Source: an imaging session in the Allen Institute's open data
# Still stripes, sliding code: the visual cortex of a mouse that brakes but rarely licks

For an hour, a mouse ran in front of motionless stripes that switched between vertical and horizontal at irregular intervals of about nine seconds. A lick after each switch would have earned water. The mouse almost never earned it, yet it braked at 99% of the switches that came while it was running.

Its primary visual cortex held two surprises. The neurons did not fall quiet in front of an unchanging picture. They represented it in turns, and the last group kept growing brighter for eight seconds or more. And nearly all the cells that told two vertical patterns apart at both ends of the hour had reversed their preference, while those that told two horizontal patterns apart kept theirs. The reversal looks like a cortex rewiring itself. More probably it shows a largely stable cortex behind an eye that slowly turned, although the eye itself was not measured.

## The circuit and the experiment

The primary visual cortex (V1) receives signals from the retina through the thalamus. They arrive chiefly in layer 4 and spread to layers 2 and 3 above it. Layer 1, at the surface, holds a sparse set of inhibitory cells among fibres from distant brain areas. Many V1 neurons prefer edges of one orientation. Those called simple cells also care exactly where the light and dark bars fall on the retina, a property known as spatial phase.

The mouse was a four-month-old female, head-fixed on a running disc, at the static-grating stage that begins the Allen Institute's change-detection training (Groblewski et al., 2020). There were four gratings: two vertical and two horizontal, each pair taken here to be the same stripes with black and white exchanged. I call the members of a pair its two versions. One grating replaced another 357 times, always at right angles and with no blank between. Five minutes of grey screen came before and after, and a short repeated film ended the session.

Excitatory and inhibitory neurons alike carried the calcium indicator jGCaMP8s, concentrated in their cell bodies. A two-photon microscope followed 4,009 of them, 9.5 times a second, in eight stacked planes 400 µm wide and 37 to 314 µm deep. The top plane had the sparse look of layer 1, and the deepest planes probably reached at least layer 4. Activity is given as ΔF/F, the percentage by which a cell's fluorescence exceeds its baseline. All measurements come from this one session, and the mechanisms offered are interpretations.

## 1. The legs report changes that the tongue misses

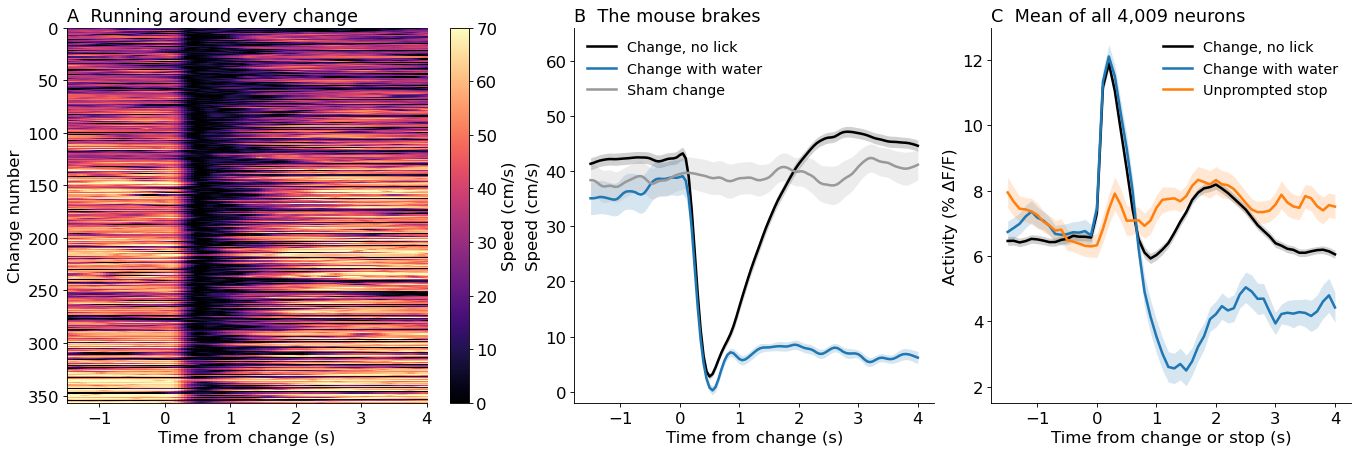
By the task's own measure, the mouse had not learned. It licked within the allowed second after 8 of 323 changes, and after 2 of 49 sham changes in which the picture stayed the same. Another 34 changes came with free water. The mouse licked within three seconds on every one of these, so it was willing to drink.

The running disc tells a different story (panels A and B). The mouse was running at 320 changes, typically at 46 cm/s. On 317 of them its speed fell by more than half within a second, against 5 of 40 sham changes, and on 290 it nearly or fully stopped. Slowing began after about a tenth of a second and reached half speed at a median of 0.28 s. When no lick followed, the mouse was back to half speed by 1.2 s. Of 285 running trials scored as misses, 282 contained this brake. The mouse had detected the change, and what it lacked was the step from detection to licking.

Braking was present from the first change. It softened only in the last quarter of an hour, when near-complete stops fell from 99% to 66% of running trials, although by then the mouse was also running faster.

Sudden light is known to arrest a moving mouse through a pathway from visual cortex to the superior colliculus in the midbrain (Liang et al., 2015). Such a reflex would fit the speed and regularity seen here. A learned pause to check for water is also possible, since earlier training normally pairs changes with free drops.

## 2. The first cortical burst is visual and does not wear out

Each change set off a burst across the population (panel C), and half of all neurons responded clearly to the arrival of at least one grating. In every plane the burst reached half height within about 40 to 85 ms, well before the mouse had lost half its speed. Mean activity rose by 4.8 percentage points. When the mouse stopped unprompted in front of an unchanged grating, as it did on 48 comparable occasions, the rise was only 1.0 point. Braking therefore explains little of the burst.

After a few larger responses at the very start, the burst did not habituate. Across the four quarters of the hour it measured 4.5, 4.7, 4.8 and 4.9 points. One possible reason is that each orientation's inputs rest for several seconds while the other orientation is on screen. Faster running later in the hour may also have masked some decline, since the burst was smaller, at 2.9 points, when a change found the mouse barely moving.

Larger bursts did not bring faster braking: over some 300 changes the correlation was near zero. These neurons are early enough to help trigger the stop, but nothing here shows that they do.

## 3. Most neurons still signal the picture seconds later

Between 4 and 6.5 s after a change, 85% of neurons still distinguished among the four gratings. For many the difference was modest, but in 27% of all neurons the grating accounted for over a quarter of the variation between trials. The population's activity at that late time identified the orientation on every held-out trial, and likewise the version of every horizontal grating.

This lasting activity depended sharply on where the bars lay. The 1,627 cells that favoured a horizontal grating averaged 18% ΔF/F for their preferred version. For the other horizontal version they averaged 2.4%, no more than the 3.0% they gave to vertical stripes and less than their 4.7% on a grey screen. As a group they treated the right orientation in the wrong position as no better than the wrong orientation. Only about one in seven responded well to both versions.

That is how simple cells behave, or any cell that needs light or dark at one spot. A plausible source is sustained thalamic input, perhaps refreshed by small tremors of the eye in a running animal. The fall below the grey-screen level could reflect inhibition from cells that prefer the other patterns, or simply a loss of drive when the wrong shade covers that spot.

Lasting selectivity became commoner with depth. It was found in 46% of cells in layer 1, 67% at 77 µm, and 93 to 96% from 234 µm down, and the gradient remained among cells with similar recording noise. It is not special to still pictures, because reliable responses to the film also rose with depth, from 74% to 99% of cells. A similar rise in responsiveness towards layer 4 has been reported before (O'Herron et al., 2020).

## 4. Different cells carry the first second and the sixth

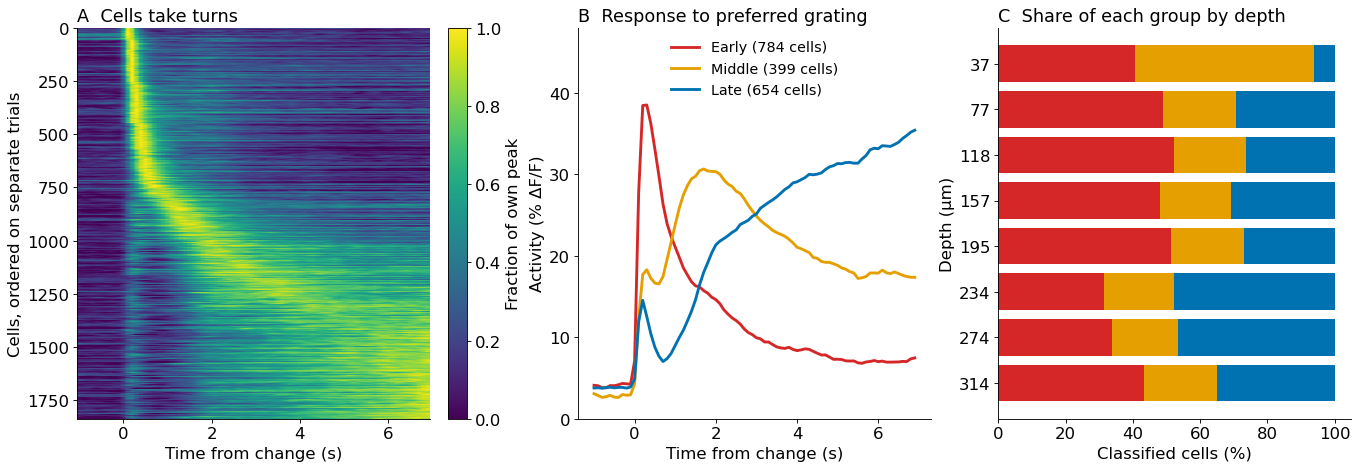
The cells that announced a grating were largely different from those that sustained it. Among 1,837 neurons with a clear, repeatable response peak, peak times formed a continuum, divided here at 0.85 and 3 s into three groups (panels A and B). About 88% of these cells fell in the same group on separate sets of trials.

Early cells, 43% of the total, jumped to 39% ΔF/F within a third of a second and sank to 7% by six seconds. Middle cells, 22%, peaked at about 30% just before two seconds. Late cells, 36%, gave a small initial twitch, dipped, and then climbed from 9% at one second to 34% at six. During 23 horizontal gratings that lasted more than 15 s, the late cells kept brightening until about 13 s. During 22 equally long vertical ones they levelled off at about 8 s.

The population pattern changed accordingly. The pattern that separated the two horizontal versions in the first half second correlated at only about 0.2 with the one that separated them at 4 to 6.5 s, although each repeated across trials at above 0.9. The handover was not total: the small shared part was enough for a readout of the early pattern to name the horizontal version on 99% of trials seconds later.

Late cells were commonest at 234 and 274 µm, near the presumed thalamic input layer (panel C). They made up 47% of the classified cells there, against 28% between 77 and 195 µm and just 2 of 32 in layer 1.

Their dip and first steep rise overlapped the brake and restart, and the rise came about half a second later when the mouse was slow to restart. The later climb was not simply the mouse regaining speed. On 71 of 72 trials with sustained running, they brightened between three and six seconds while mean speed stayed level. The signal came from the cell bodies, with little contribution from the surrounding mesh of fibres, and it halved within about 0.3 s once the grating was replaced.

Still, calcium accumulates, and fluorescence probably exaggerates the climb. The late cells' inferred firing doubled between the dip and two seconds, then gained only about 15% more by six. In inferred firing, the whole population's late signal for stripe position was about one seventh of its brief opening peak.

Other work shows that V1 contains both cells that weaken and cells that strengthen during ten seconds of drifting stripes, according to their balance of input from parvalbumin and somatostatin interneurons (Heintz et al., 2022). A plausible account here is that the opening burst recruits inhibition that holds the late cells down, and that they emerge as it fades.

## 5. The code for vertical stripes slides by half a cycle

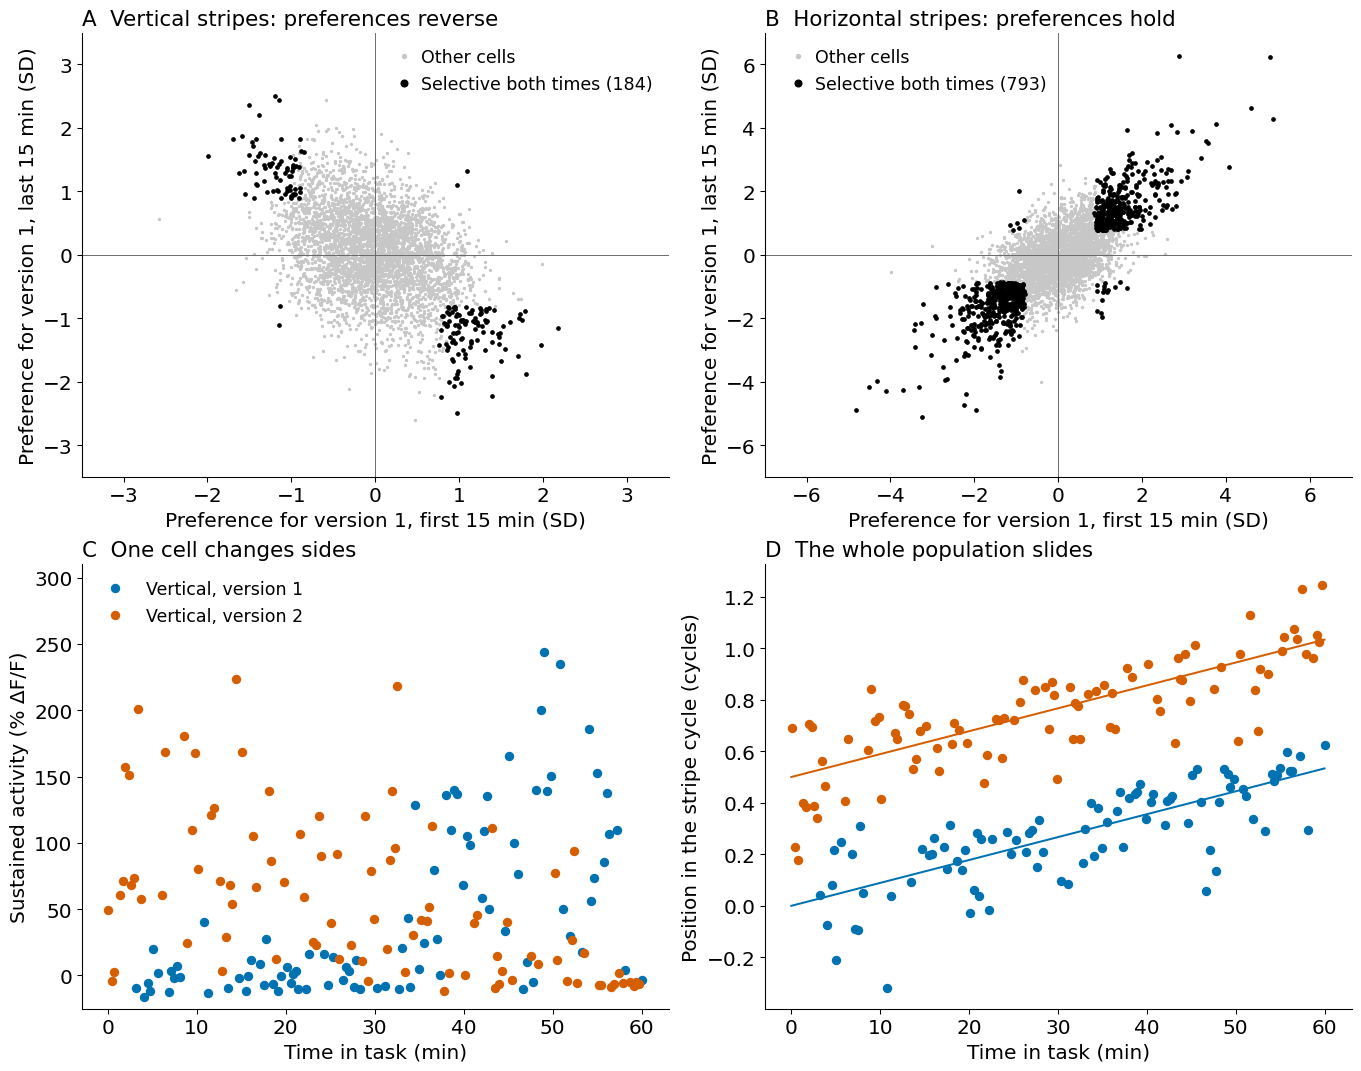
In both the first and the last quarter of the hour, the lasting activity of 184 neurons clearly favoured one vertical version over the other. Of these, 180 preferred opposite versions at the two times (panel A, with one cell in panel C). Shuffling the versions never produced more than two such cells. Among 793 neurons that distinguished the horizontal versions at both times, only 21 reversed (panel B). Preference for orientation itself reversed in 7 of 1,016.

These are the clearest cases. Of some 500 cells with a vertical preference in the first quarter, 86% leaned the other way in the last, most of them weakly. Across all neurons, early and late preferences correlated at −0.4 for vertical stripes and +0.6 for horizontal ones, so the swap was incomplete and the horizontal code was not entirely fixed.

A downstream circuit that learned the two vertical patterns in the first quarter would have been badly misled. Such a readout was right on 98% of vertical trials in the second quarter, 61% in the third and 25% in the last. The equivalent readout for horizontal stripes was right on all 137 later trials.

The reversal was gradual and orderly. The population's lasting responses to vertical stripes lay around a ring, as expected if they encode position within a repeating light–dark cycle. The two versions sat on opposite sides of the ring and travelled around it together, at 0.53 cycles per hour (95% interval 0.46 to 0.61; panel D). Half a cycle is the width of one bar. By the end, each version had reached roughly the place on the ring where the other had begun.

Individual trials also scattered around this trend, typically by 0.08 cycle. Cells above and below 200 µm, taken as separate populations, agreed on these fluctuations almost perfectly (correlation 0.96). The code could also move within seconds. It shifted by a median of 0.12 cycle when the mouse stopped unprompted, against 0.02 during steady running. Whatever moved the code moved it at upper and lower depths together, both forwards and backwards.

A sideways shift of gaze would do exactly this. It carries vertical bars across each cell's patch of the visual field, but slides along horizontal bars without changing them. Rapid eye movements in head-fixed mice are known to be largely horizontal (Zahler et al., 2021). Synaptic plasticity offers no obvious reason to spare one orientation or to wander back and forth in step across layers.

Other explanations fare poorly. The focal plane moved by less than 1 µm, and optical drift should have affected both orientations. The reversal appeared in uncorrected fluorescence, on trials without licking (177 of 181 cells), and within a restricted range of running speeds (93 of 97). No eye measurements were available, however, so the gaze shift remains an inference. Why the eye's usual position would creep in one direction for an hour is unknown; a slow change in posture or arousal is my guess.

Changes in behaviour are known to masquerade as drift in neural codes (Sadeh and Clopath, 2022). This session may be an extreme case, with the horizontal stripes as a built-in control.

## 6. A second wave follows the stop, and drinking lowers activity

After the opening burst, mean activity dipped and rose again in a second wave near two seconds. Its timing partly followed the return to running. It peaked at 1.7 s on trials when the mouse restarted after about 0.8 s, and at 2.5 s when it restarted after about 2.2 s, although the link on single trials was loose (correlation about 0.2). A similar rise followed unprompted stops in front of a grating. Part of what looks like slow visual dynamics, especially in the middle cells, therefore probably belongs to the mouse's own stop and start. Restarting is not the whole cause, because activity also rebounded by two points on water trials, while the mouse stayed slow.

The wave stood highest in layer 1, at 4.0 points above the level before the change, against 0.8 to 1.8 in deeper planes. Cells at 234 and 274 µm swung at least as far, but from a dip about 2.5 points below that level. Movement alone did not explain the excess in layer 1, which rose no more than the other planes after unprompted stops.

On the 42 trials with water, the mouse drank. The opening burst came before drinking began and was untouched, with early cells reaching 39% ΔF/F with or without water. At one to two seconds, early cells were about a fifth less active than on dry trials, and the other two groups about half as active. Near their usual peaks, middle cells fell from 29% to 15%, and late cells from 32% to 19%. Overall, 35% of neurons were less active during drinking and 13% were more active.

Running is known to strengthen V1 responses (Pakan et al., 2016), and losing that boost is the simplest explanation. It is probably incomplete. Brief unprompted stops lowered the late cells by only a tenth. And at 1 to 1.5 s, mean activity was 2.8% on water trials against 5.3% on 28 dry trials with equally slow movement. Drinking may bring a further change of state, although the surrounding tissue dimmed too, and narrowed eyelids or tissue movement during licking could contribute.

## 7. A few cells follow other rules

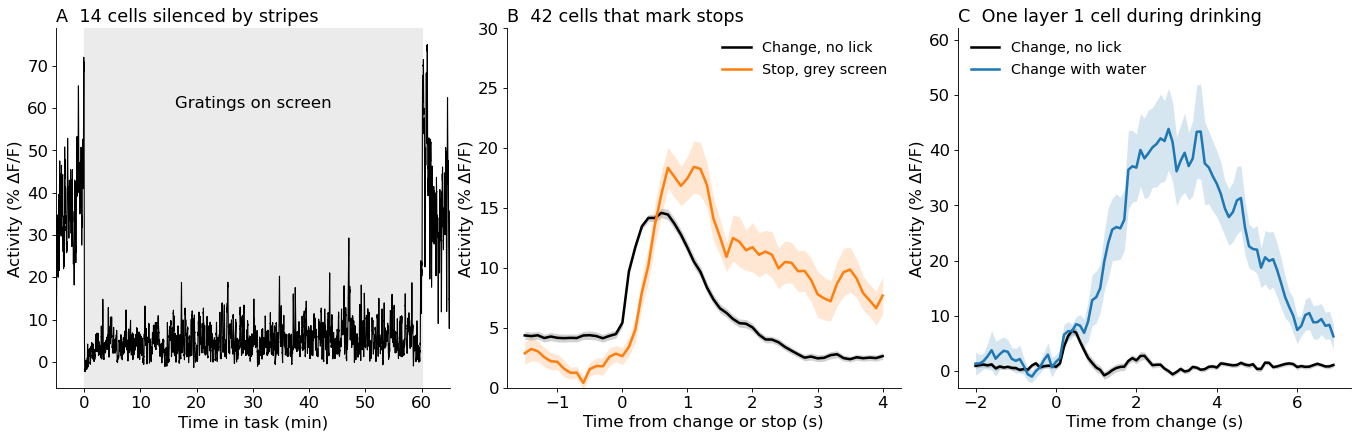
Fourteen neurons were active on the grey screen and nearly silent for the entire hour of stripes (panel A). They averaged 40% ΔF/F before the task, 5% during it and 42% afterwards. Eleven lay at 118 µm or shallower. On the grey screen nine were more active when the mouse ran, while four preferred rest. Inhibitory cells expressing the peptide VIP are known to be driven by running and suppressed by high contrast (Millman et al., 2020), so the nine may be VIP cells. Nothing in the recording confirms their type.

Forty-two neurons, about 1%, brightened when the mouse stopped unprompted, even on a blank screen (panel B). A typical one did so on just over half of the stops, and about as many other cells dimmed. Randomly shifted times yielded no such cells. As a group the 42 also responded after changes to all four gratings, peaking at about 0.6 s, when the mouse was slowest. Judged by the task trials alone, they could pass for general change detectors. They more probably carry a signal about stopping or an accompanying eye movement, though a small shift of the tissue during braking cannot be excluded.

One layer 1 neuron looked like a reward cell (panel C). It reached 39% ΔF/F two to four seconds after changes with water, against 1% after dry ones, and responded on 38 of the 42 water trials. Yet it responded about five times more strongly to one passage of the film, when no water was given. It may be a visual cell whose view changes when the mouse drinks.

## What this cortex offers a learner

Before the mouse had learned when to lick, its V1 already supplied a fast, undiminished signal of each change and a lasting record of the picture. Orientation was the dependable part of that record. The position of vertical bars was represented in fine detail, but apparently relative to the eye, so that its meaning on the screen reversed within an hour. A circuit learning this task would do best to listen to the burst, or to pool cells across stripe positions. Whether learning takes either route is a question for later sessions.

